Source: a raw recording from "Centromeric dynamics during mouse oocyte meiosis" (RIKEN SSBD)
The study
The collection holds confocal time-lapses of mouse oocytes on SUMO, PIAS ligases, Sgo2 and PP2A at centromeres, and on centromeric cohesion. Sgo2 (shugoshin 2) is known as a protector of centromeric cohesion that works with PP2A.

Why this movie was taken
It is one of several recordings of oocytes expressing Sgo2-SunTag, apparently to follow Sgo2 in living oocytes. No treatment or strain is given. Left panel: Sgo2-SunTag (green) and H2B-mCherry, marking chromosomes (magenta), as a maximum projection of 10 planes 2.5 µm apart, so objects at different depths overlap. Right panel: transmitted light, middle plane only. 141 frames, about 2.1 min apart, 0 to 293.9 min; the meiotic stage at the start is not recorded. The field is 30 µm (0.085 µm per pixel), so chromosomes can lie outside it. Whole-field jumps are probably microscope re-centring. Images are smoothed, gamma 0.8, with fixed contrast per channel; a weak channel can show mostly background, and bleaching is uncorrected.
Question the movie was meant to answer (inferred): where is the Sgo2 signal relative to the chromosomes, and do its level or position change over time as the chromosomes move?

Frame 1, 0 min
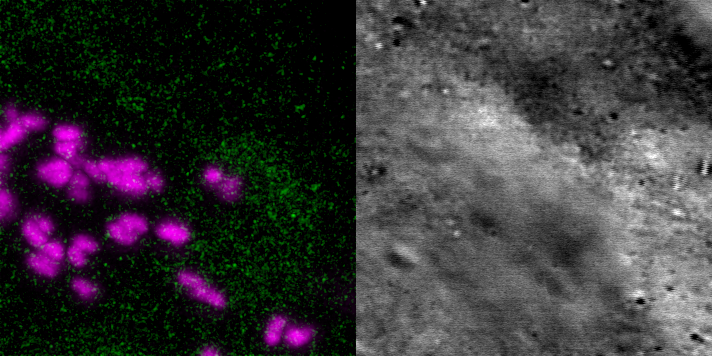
This oocyte is very probably just leaving meiosis I. It began with 20 bivalents, each a pair of homologues joined by crossovers and by cohesin along the arms. At anaphase I, separase cuts arm cohesin and the homologues part as dyads, pairs of sister chromatids. In other work, Sgo2 brings PP2A to centromeres, where it keeps Rec8 cohesin dephosphorylated and uncleavable, so that sisters stay together until meiosis II. Sgo2-SunTag should show where this protector sits, and H2B-mCherry what the chromosomes are doing.

The separate, condensed bodies, several two-lobed, cover about 3 µm² each, against 8-10 µm² for metaphase I bivalents in the companion recordings, which suits dyads better. They are strung out along a smooth, elongated, organelle-poor zone, as on an anaphase spindle. Some lie outside the field and no partner set is visible, so the separation itself is not seen.

Sgo2 forms no chromosomal foci; its grainy signal is, if anything, weaker over chromosomes than in cytoplasm. In all three companion oocytes bivalents carry bright Sgo2 foci, which disappear within minutes of homologue separation. Known work likewise finds most Sgo2 displaced at meiosis I exit (PMC12436617). Prometaphase I before Sgo2 loading is possible but fits less well.

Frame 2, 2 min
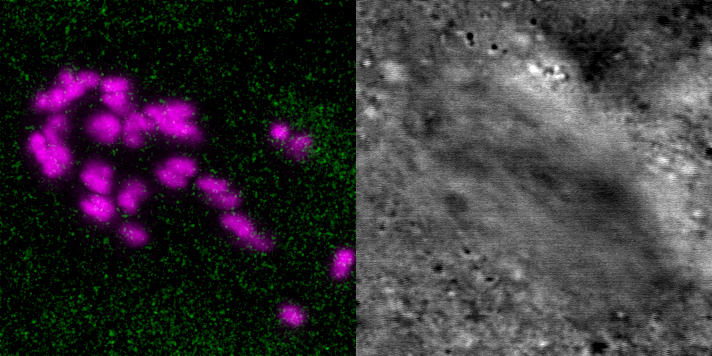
The separated dyads are probably being drawn together toward one side of the anaphase I spindle, while a few lag behind. Most of the group shifted with the cytoplasm, so that move is probably re-centring. Against it, the outlying two-lobed body drew roughly 1-2 µm further from the main group, while two neighbouring bodies on the near side came closer together.

More of the group is now in view: about 16 bodies lie around a sparsely occupied centre, with a trail of others stretching away along the organelle-poor zone. A trail on one side only is what laggards between two separating sets would look like, although the second set is not in view. The zone is elongated with faint streaks along it, as expected of a spindle, which is unlabelled.

Sgo2 still forms no centromeric foci. Its denser patch stayed beside the outlying body through the shift, so it is probably real cytoplasmic signal.

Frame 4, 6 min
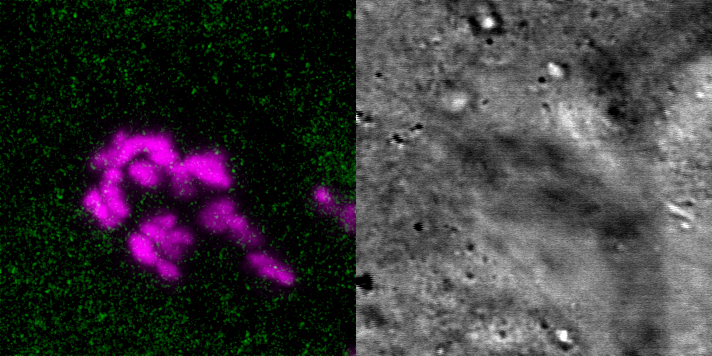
The dyads are closing ranks, as chromosomes do in late anaphase and telophase I when kinetochore microtubules shorten toward a pole. The main group shrank by roughly 2 µm across, beyond the shift it shares with the cytoplasm; separate bodies along its far side merged into an arc, while those on the near side became a tight cluster. A tilt of the group could also shorten it in projection, and several chromosomes did dim as if changing depth. The centre of the group stays sparsely occupied.

The outlying body did not join in: it stayed apart from its neighbours, and its lobes separated from about 2 to nearly 3 µm. It may be two lagging chromosomes, or sister chromatids coming apart too early; rotation is also possible.

Sgo2 specks over the chromosomes remain noise-like and form no repeatable foci, so the protector is still not detectable on centromeres.

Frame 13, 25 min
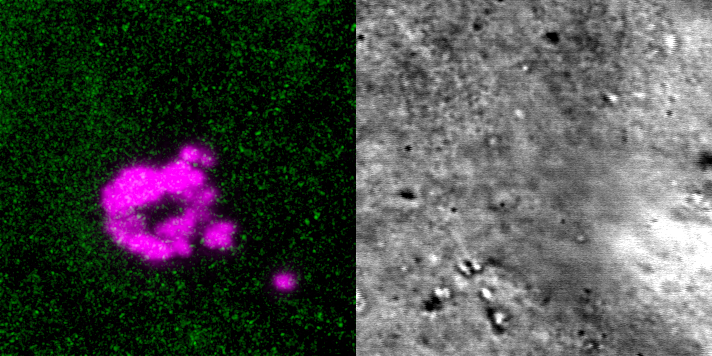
The chromosomes are contracting into the compact mass that follows anaphase I, and laggards are being pulled in. The loose group closed into a ring by about 17-19 min and is now roughly 10 µm across with few chromosomes in the middle. Between 13 and 23 min two outlying bodies moved in and reached its edge, covering about 0.6-0.9 µm/min relative to the group. A third, farther out, closed from about 20 to 12 µm from the ring's centre but remains detached. Sustained motion toward the group is too directed for drift, so microtubules probably reel these chromosomes in.

All the laggards approach from the same side, along the line of the organelle-poor zone, as expected if they had been left between the two separating sets. The ring is probably the retained set seen nearly end-on.

The earlier outlying two-lobed body was two bodies: its lobes parted to about 5.5 µm, then approached the ring separately. They could be two dyads or the separated sisters of one.

Sgo2 stays diffuse and grainy, without foci.

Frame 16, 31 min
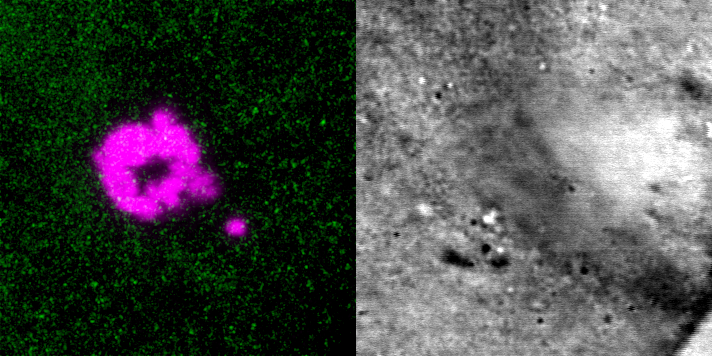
The last visible laggard is being drawn to the telophase chromosome mass while the mass itself packs more tightly. In about 6 min this chromosome moved from roughly 12 to 8.7 µm from the ring's centre, approaching in each frame and independently of the field shift. Its average of about 0.5 µm/min is a little slower than the earlier arrivals. Sustained motion toward the group again favours microtubule-based pulling, although cytoplasmic flow could contribute.

At the ring, the previously detached neighbour now overlaps the edge, and the thin part of the far arc has filled in. This neighbour varies in brightness, so depth may account for some of the apparent contact. The centre stays almost free of chromosomes and the ring is about 9-10 µm across. Beside the group, transmitted light shows a bright dome bordered by a dark crescent; similar contrast flanks the first polar body in the companion recordings, so this may be that polar body or the cortex beneath it.

Sgo2 still shows no repeatable foci: a brighter speck on the ring appears only at 31 min.

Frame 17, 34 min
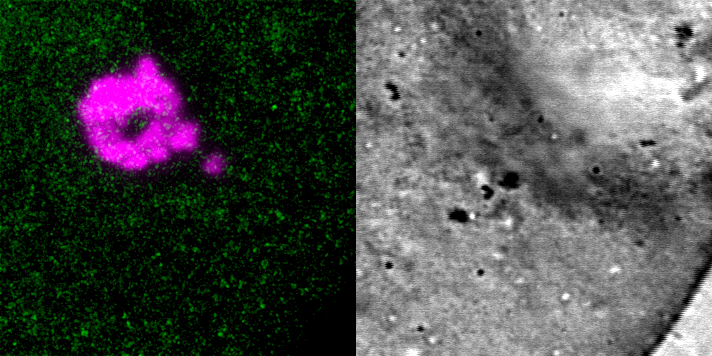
The last laggard is still being drawn into the telophase chromosome mass. In one frame interval it moved from about 8.7 to 7.7 µm from the ring's centre, again near 0.5 µm/min, and its gap to the chromosome at the ring's edge closed by roughly 1 µm. Unchanged speed after the whole-field shift favours sustained microtubule-based pulling. It also dimmed, so it is probably moving in depth too.

The edge chromosome looks brighter and more compact but still bulges outward, and another protrudes elsewhere on the rim, so neither is fully integrated. The mass keeps its size and nearly empty centre.

Sgo2 shows no foci; the specks over the ring and its centre resemble those elsewhere. Its diffuse signal does fall away outside the oocyte's edge, now in view, so it is partly cellular rather than detector noise alone. Unbound SunTag detection protein or autofluorescence could contribute.

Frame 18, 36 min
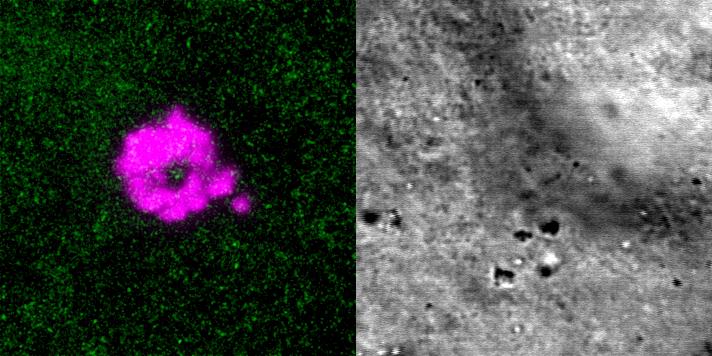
The last laggard is still being carried into the chromosome mass. Against the ring, which shifted with the cytoplasm, it moved from about 7.5 to 6 µm from the ring's centre, again close to 0.6 µm/min, and its gap to the edge chromosome narrowed by almost 1 µm. Continued steady approach supports microtubule-based pulling. It also regained brightness, so its earlier dimming was probably a change in depth rather than loss of signal.

The edge chromosome still projects from the rim. The clear centre now looks rounder and better defined, which could mean that chromosomes shifted within the mass or that the ring turned more face-on; one frame cannot decide.

A few Sgo2 specks lie in that chromosome-free centre, as they did at 34 min, but they are faint, do not match in position, and show up there partly because no H2B signal masks them. No specks on or beside the chromosomes rise above those in the surrounding cytoplasm, as expected while centromeres are stripped of Sgo2 between the divisions.

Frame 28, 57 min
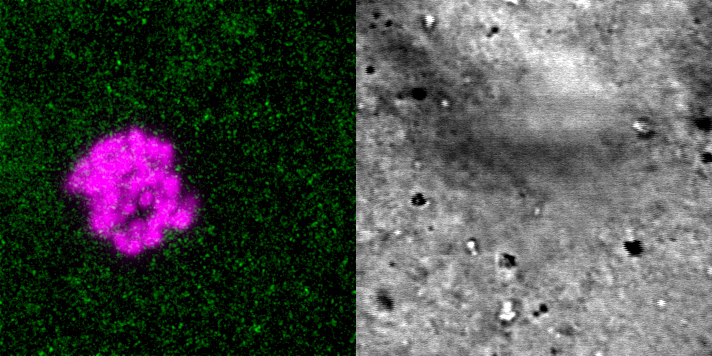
The last visible laggard has joined the chromosome mass, and the oocyte is in the short pause between the divisions. Mammalian oocytes pass from meiosis I to II without an intervening interphase and with chromosomes still condensed (PMC4418673). The laggard touched the edge chromosome by 40 min and merged with it by 42 min; its approach slowed from about 0.6 to roughly 0.2-0.3 µm/min, perhaps because it met crowded chromosomes.

The mass was tightest at about 30-45 min, then began to ease. From about 50 min chromosomes became easier to tell apart: one bulged outward on the side opposite the laggard's entry and stayed there through 57 min, while others encroached on the clear centre. The group broadened slightly, to about 11 µm. A new spindle may already be reorganising them, but a tilting ring could look similar, and the near rim's brief dimming at 50-52 min does suggest movement in depth.

Sgo2 specks in the centre had largely gone by 42-46 min, so they were not stable signal. The chromosomes still carry no persistent foci, which fits the Sgo2-free compact stage of the companion oocytes.

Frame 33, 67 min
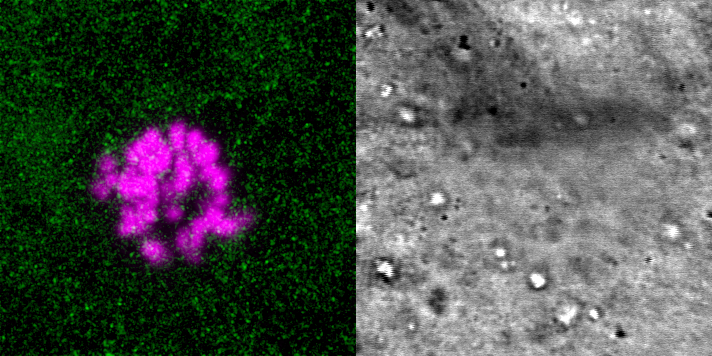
The compact mass is loosening and its chromosomes are becoming distinct, probably because the oocyte is entering prometaphase II and a new spindle is growing among them. The group grew from about 11 to 12-14 µm across between 57 and 67 min, mostly after 61 min. Gaps opened gradually along the near rim, where one body now stands almost alone, and a two-lobed body on the flank has nearly detached. Opposite it, a chromosome reaches farther outward by 67 min.

Because the group widened along both axes, tilting alone is a poor explanation. Microtubules could be spreading the chromosomes together or pulling them individually; both are guesses, since the spindle is unlabelled. Several outlying bodies dimmed by 67 min, so some chromosomes are probably also moving in depth. The companion oocytes open the same way after their compact stage.

Sgo2 still gives only shifting specks over the chromosomes and diffuse cytoplasmic signal. Even these better-separated chromosomes show no repeatable foci, so reloading of centromeres has not yet become detectable.

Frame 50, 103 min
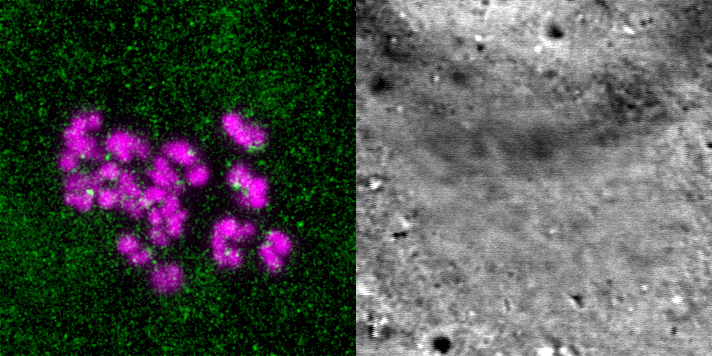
Sgo2 has returned to the chromosomes as the mass opens into separate dyads. The first foci rise above the cytoplasmic specks at about 76-80 min and become brighter and more numerous through 97 min. In the companion oocytes Sgo2 likewise reappears about 80 min after it is lost at anaphase I, just as the compact mass loosens. This matches the known re-recruitment of Sgo2 on the way to metaphase II (PMC12436617), so reloading is a better explanation than improved visibility, though better separation also helps detection.

One focus stayed at the same end of an elongated body through 97 min, and another recurred on a flank body, brightest around 90-97 min. Because they travel with chromosomes, they are not noise. A position at chromosome ends or between lobes fits mouse centromeres, which lie near chromosome ends.

The group widened from about 14 to 20 µm, and from about 12 to 16 µm across. About 20 bodies can be made out, several two-lobed or crescent-shaped, as expected of dyads still joined at the centromere. Growth of the unlabelled meiosis II spindle probably spreads them. No plate has formed.

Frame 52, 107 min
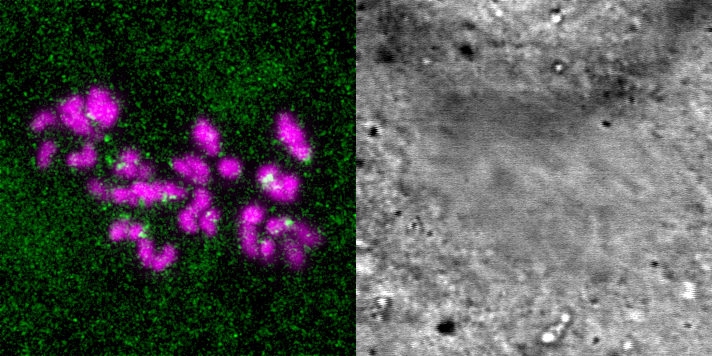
The dyads are spreading mainly along one axis, while Sgo2 foci stay bright and numerous on them. The group lengthened from about 20-22 to 25-26 µm in 4 min but stayed about 16 µm across. Bodies at both ends moved outward, and the compact cluster opened into small outlying bodies and a row of overlapping chromosomes. A meiosis II spindle elongating toward bipolarity could carry chromosomes this way, though tilt or compression could contribute. No plate forms.

Sgo2 persists at the outer end of the elongated body and returns strongly on its two-lobed neighbour: at 105 min between the lobes, at 107 min as a bright, closely spaced patch on one lobe. Crescent bodies carry foci on their inner side. That is where sister centromeres would sit in a dyad whose arms have already parted. They were clearest at 105 min, so focus affects detection. Short-lived doublets about 1 µm apart could be paired sister centromeres, but stable pairs remain unproven.

The small bodies at the end of the group raise the possibility that some sister chromatids are already separate.

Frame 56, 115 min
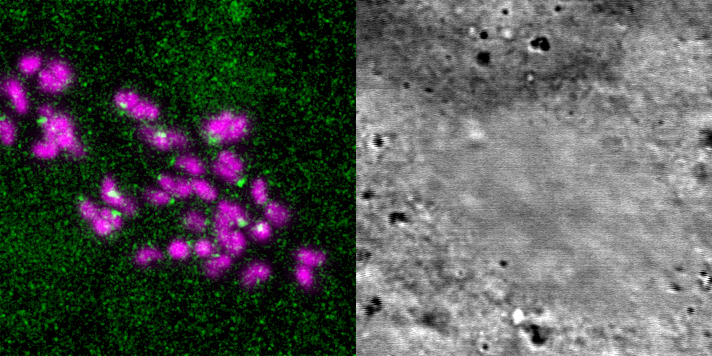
The chromosomes are dispersing along almost a full spindle's length, and sister chromatids are probably coming apart as they do so. From 107 to 115 min the group's long axis grew from about 26 to at least 30 µm, with bodies leaving the field. About 30 bodies are visible, more than the 20 dyads of meiosis II, and many are smaller than the two-lobed bodies of 94-103 min. Loss of centromeric cohesion would produce this; uncovering of overlapped chromosomes contributes. In other work, eggs depleted of Rec8 likewise release single chromatids that scatter (PMC12618256). One end cluster also drew apart, though a chain of chromosomes bridged the gap at 113 min, so this is not an orderly anaphase. Separation is not complete: one two-lobed body looked split at 109-111 min but was a single crescent again at 113 min.

Sgo2 is bright. A focus stayed on the inner side of that two-lobed body from 109 to 115 min, and others recurred along one flank, often where neighbouring bodies meet. These could be sister centromeres in contact, or overlap in projection. Bright Sgo2 therefore does not by itself show that cohesion is holding. Rapid rearrangement prevents pairing most foci reliably.

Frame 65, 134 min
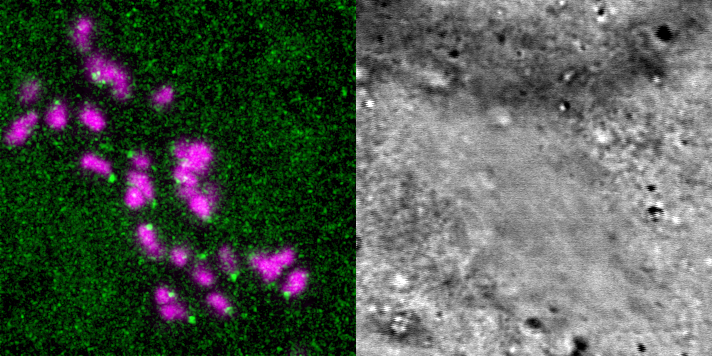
Most chromosomes now look like single chromatids strung along a long meiosis II spindle, with no plate and no lasting split into two groups. Isolated bodies have shrunk to about 2 µm², less than half the size of those at 94-103 min, and many are short rods. The array spans about 35 µm but is somewhat narrower, and its long axis has swung by roughly 20°, although chromosomes cut off at the field edge limit that estimate. At 134 min it follows the smooth, organelle-poor band, which probably marks the spindle. A gap between two groups at 126-128 min was bridged again by 134 min, arguing against anaphase. Neighbours regroup within minutes, as expected when chromatids without a sister cannot build tension and their attachments stay unstable.

Sgo2 sits at chromosome tips, often just beyond the H2B signal and usually at one tip only, as expected for a chromatid with a single centromere. A two-lobed body with foci at opposite ends at 126 min could be two neighbouring chromatids or a dyad under tension. Centromere-led pulling could place Sgo2 ahead of the chromatin, but movement between channel exposures could also offset it.

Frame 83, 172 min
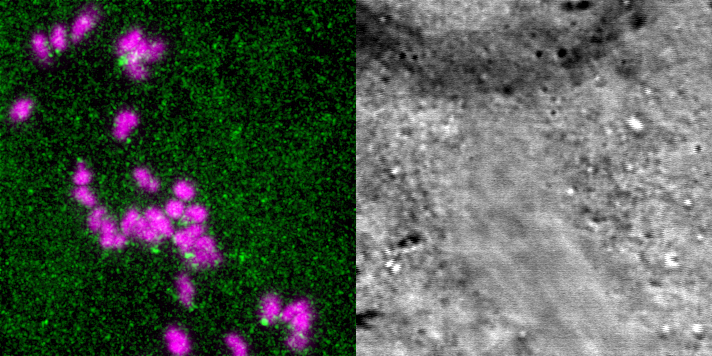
Part of the chromosome set is now gathering midway along the spindle-like zone, while other chromosomes remain spread toward both ends. An open ring of bodies at 147 min became a crowded band by 153 min. That band loosened into two clumps by 160 min, then rejoined, and at 172 min it spans roughly 12 µm. It lies obliquely to the long axis and is lumpy, so this is unstable congression rather than a metaphase II plate. Bodies at the ends hold the whole array at 34 µm or more. Three separate groups do not suggest anaphase. Fine streaks along the smooth band at 172 min further support a spindle there. The small round bodies are probably single chromatids; with no sister to pull against they cannot biorient, so such a gathering would not be expected to last. Those over the dark crescent beyond one end could lie near the cortex or in a polar body.

Sgo2 foci persist at chromosome edges, including one apparently retained on an end-group body from 166 to 172 min. Clear foci have become fewer and fainter since 126 min, while the H2B signal has held steady. Depth and overlap in the crowd contribute, but some loss of centromeric Sgo2 is possible.

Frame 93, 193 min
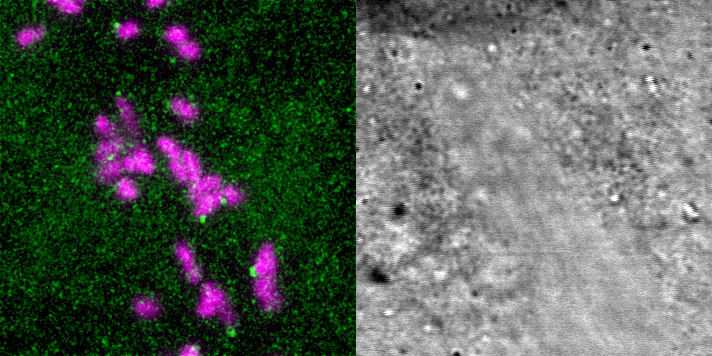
The chromosomes again failed to hold a central alignment. The crowded band narrowed into an oblique row by 176 min, broadened by 183 min and loosened from 187 min. By 193 min it is two neighbouring clumps, one stretched along the spindle-like zone rather than across it. Chromosomes remain toward both ends, and the large end body came closer until 183 min, then drew away again. Such reversals fit attachments that keep forming and failing, as expected of chromatids that have no attached sister to provide opposing tension. The persisting central group argues against anaphase II.

From about 183 min, several chromosomes look more rod-like and lie roughly parallel to the smooth band, as if pulled along it. Sgo2 caps the outward-facing tips of slender bodies on one side at 183-189 min, which fits centromeres leading toward a pole. With only one tip marked, these are most simply single chromatids, though a dyad with a hidden second focus is possible. A large end body carries a flank focus at 187 and 193 min; it may be a cluster or a remaining dyad. Sgo2 foci also recur in the central crowd, so their scarcity there at 172 min was not complete loss.

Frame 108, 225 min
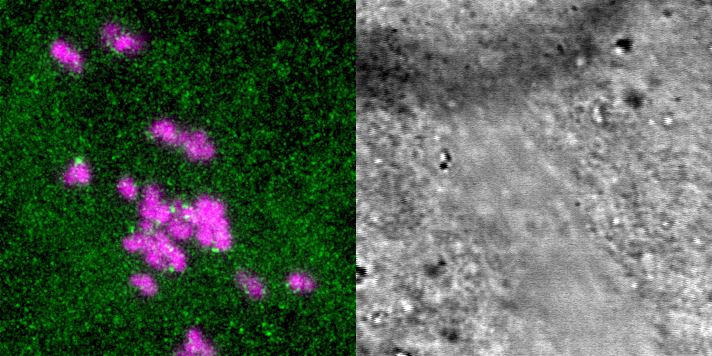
The chromosomes are making another attempt to congress, and the central group has recruited more of them. Its two clumps closed into an open ring by 204 min, and at 210 min strings of bodies stretched away along the spindle-like zone. The group then packed together from 214 min and now measures about 9 by 7 µm, against roughly 12 by 10 µm at 193 min. The large end body approached from 210 min and had probably merged with the group by 218 min, so its attachments changed enough to let it move to the middle. Several bodies remain toward both ends, so no metaphase II plate or anaphase is evident. Two lie over the dark crescent capping the smooth zone, perhaps near or past a pole or in a polar body, though they may sit at another depth.

Sgo2 marked that end body's flank through 204 min and was bright again at 214 min on the corner facing the group. Another outlying body keeps an outward-facing tip focus from 214 to 225 min, supporting stable centromeric residence there. Sgo2 recurs inside the crowd too. Clear foci are nonetheless scarcer than at 190 min, against a cytoplasmic signal that keeps rising.

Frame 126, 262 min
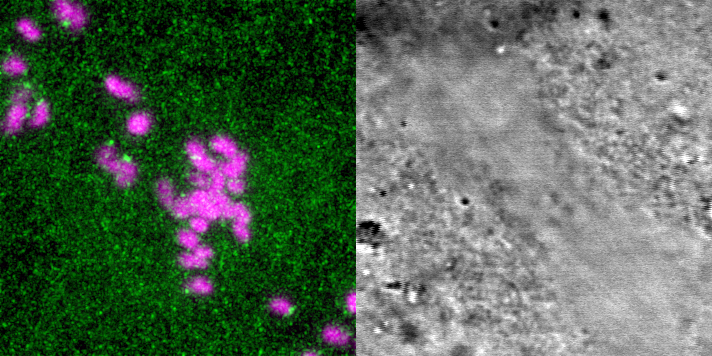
The chromosomes again failed to hold a central alignment. Their group formed a tight ring by 231 min, loosened to about 11 µm by 244 min, and by 256 min had become clumps with arms reaching outward. At 262 min it is an uneven column, roughly 13 by 8 µm, still oblique to the spindle-like zone. One arm probably broke away toward the nearer pole between 256 and 262 min, as the two-lobed body now beside the group. About nine bodies occupy that end; few are in view toward the other, which the field crops. With the central group persisting, this is scattering rather than anaphase II. Repeated capture and loss of microtubules by single chromatids is the likeliest explanation.

Sgo2 is still seen in bright foci on the two-lobed body and at an outward edge of a body toward the opposite pole, and at 231 min several foci faced the ring's opening. Overall, however, it is fading from the chromosomes: few foci now exceed the brightest cytoplasmic specks, and the strongest are roughly 60% as bright as at 113-126 min. The H2B signal has not fallen and the diffuse Sgo2 signal has risen, so overall dimming does not explain this.

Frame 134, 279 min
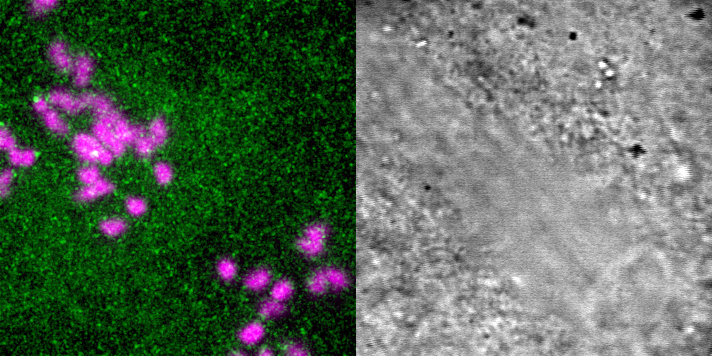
The chromosomes packed briefly, then scattered again, with strings drawn toward one pole. The main clump was about 7 µm across at 269 min, although three or four bodies had already separated on one side. From 273 min it opened into arms, and at 277 min two rows of chromosomes ran toward the nearer pole, as if pulled there. By 279 min those rows are looser and the clump is breaking up.

About ten bodies are now visible toward the other pole, many small and round like single chromatids. The gap between them and the central group widened from roughly 6 to 9 µm after 269 min. With bodies still strung out on both sides of the group, this looks more like failed congression than anaphase II. Chromatids that have lost their sisters can only be distributed at random, so an unequal split would be possible without any new cohesin cleavage.

Sgo2 marks the pole-facing tip of one row at 277-279 min and a spot within the crowd, fitting centromere-led pulling. The bright pair on the two-lobed body had faded by 265 min, and most chromosomes carry no focus that stands out from the cytoplasm, continuing the gradual decline.

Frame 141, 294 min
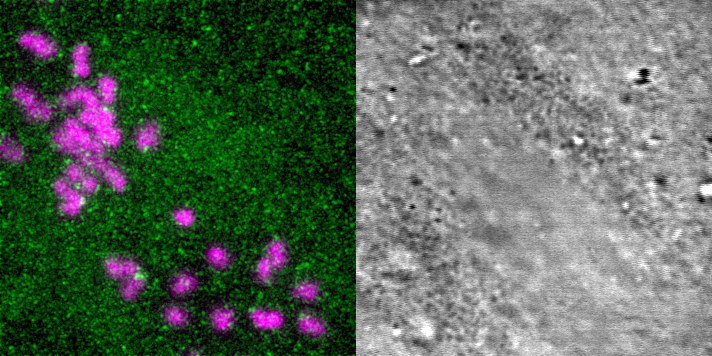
The chromosomes are still failing to settle midway between the poles, and the gap between the central group and the far group is being filled again. The central chromosomes packed into a core by 283-286 min, ringed by loose bodies, then drew out by 294 min into a column about 12 by 5 µm with arms at both ends. From 286 min, dim bodies appeared in the gap, probably entering from another depth. One small straggler moved about 2 µm away from the core in 4 min, near 0.5 µm/min, leaving it about 4 µm from the far group. This exchange argues that the gap was not anaphase II and fits continuing microtubule capture and loss. About 30 bodies remain visible, more than the 20 dyads expected, so many are probably single chromatids.

Sgo2 foci appear on the core at 290 min, at the edges of gap bodies at 292-294 min, and on the column's end. Since reloading at about 76-80 min it has sat repeatedly at chromosome edges and tips, fitting centromeres, but it has faded to little more than half its 113-126 min brightness while the diffuse signal grew. This gradual loss was not synchronous, and pairing remains unresolved.

